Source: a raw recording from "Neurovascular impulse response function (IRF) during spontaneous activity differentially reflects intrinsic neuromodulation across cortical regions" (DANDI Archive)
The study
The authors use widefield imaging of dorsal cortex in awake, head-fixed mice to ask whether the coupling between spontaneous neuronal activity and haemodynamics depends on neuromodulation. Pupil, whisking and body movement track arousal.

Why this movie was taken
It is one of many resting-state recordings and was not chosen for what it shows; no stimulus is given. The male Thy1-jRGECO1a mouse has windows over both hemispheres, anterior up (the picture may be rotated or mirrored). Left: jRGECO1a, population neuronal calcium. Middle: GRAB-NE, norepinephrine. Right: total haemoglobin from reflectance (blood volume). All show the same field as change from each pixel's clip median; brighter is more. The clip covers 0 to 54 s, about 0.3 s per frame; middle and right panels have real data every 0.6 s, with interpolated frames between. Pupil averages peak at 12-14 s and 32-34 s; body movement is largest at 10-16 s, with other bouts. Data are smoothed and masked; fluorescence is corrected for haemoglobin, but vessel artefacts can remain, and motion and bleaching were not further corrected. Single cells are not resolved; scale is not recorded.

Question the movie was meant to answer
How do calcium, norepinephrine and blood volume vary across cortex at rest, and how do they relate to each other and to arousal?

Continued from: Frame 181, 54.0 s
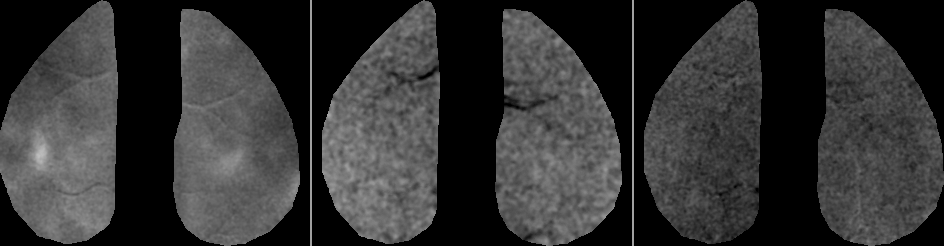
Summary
In this resting cortex, excitatory neurons change their synchronous firing in under a second and arterioles adjust blood volume more slowly; locus coeruleus axons, known to project diffusely, probably add norepinephrine. Calcium began as a one-sided lateral focus (0 s), then alternated between lateral and bilateral medial networks. During the movement bout, sensorimotor cortex was strongly recruited (11.4-13.2 s). Calcium collapsed by 13.8 s as central vessels filled, then one posterior hemisphere activated (14.4-16.2 s) and its own vessels filled from 15.6 s. Lateral bursts, largest at 21.0 s, were accompanied and followed by lateral filling at 20.4-22.5 s.

A second sensorimotor activation (30.6-33.0 s) was again followed by central filling, and a second posterior activation (34.5-36.0 s) by posterior filling. GRAB-NE was raised at 15.6-16.8 s and from 32.4 s, declining after 33.0 s, then again at 48.6-52.8 s near a movement bout but outside the pupil peaks. Cortex-wide vascular swings and motion overlay these responses.

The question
Partly. Each signal was dominated by a cortex-wide component, about 73% of variance for calcium, 77% for blood volume and 88% for GRAB-NE; calcium added regional, often bilateral patterns and blood volume added vessel-centred, local ones. After the cortex-wide part is removed, local blood volume followed local calcium most closely 0.6-1.2 s later (mean correlation about 0.46), clearest at 13.8, 15.6, 21.6, 31.8 and 35.4 s, though some bursts gained little blood. In 2 s averages, calcium and blood volume tracked pupil size (correlation about 0.7 each) better than GRAB-NE did (about 0.5); in other mice a global blood component also follows the pupil (PMC4922613).

GRAB-NE and blood volume tended to move together (correlation about 0.6), including shared falls at 9.0, 28.8, 47.4 and 53.4 s, so opposition from constriction was not the rule; vessels drained under a raised signal at 33.6-35.7 s, but calcium had also fallen. In a control mouse, a mutant sensor designed not to respond to norepinephrine showed swings as large and as long, and copied filling territories. The GRAB-NE rises here therefore cannot be assigned to release with confidence, and a norepinephrine effect on blood volume remains unproven.

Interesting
1. Lateral bursts at 19-21 s gained up to 1.6 uM of extra local blood, but a strong burst at 32.1 s gained only about 0.6 uM. Noradrenergic tone might gate neurovascular coupling, yet local filling still followed activity in the opposite hemisphere (33.6 s) and posterior cortex (35.4 s) under a raised signal. Burst duration or already filled vessels could explain the difference. Confidence is low. Test by evoking identical whisker responses while silencing or stimulating locus coeruleus, or blocking adrenergic receptors.

2. Deep calcium troughs formed in matching regions of both hemispheres (26.4, 33.6 and 51.6 s), without closely matching blood-volume patches. They could be coordinated down-states or withdrawal of thalamic drive. I am fairly confident of the troughs, not of their cause. Test with bilateral cortical and thalamic electrodes, and callosal silencing.

3. Posterior cortex of one hemisphere activated late in or just after both pupil peaks (14.4-16.2 and 34.5-36.0 s), with little response opposite, and these were the only strongly one-sided posterior events. Monocular visual cortex is less bilateral than most areas in other mice (PMC6510533), so visual input or eye movement could explain it, as could lateralised arousal drive. Two events give low confidence. Test with mapped visual areas, eye tracking, darkness, and many arousal events across mice.

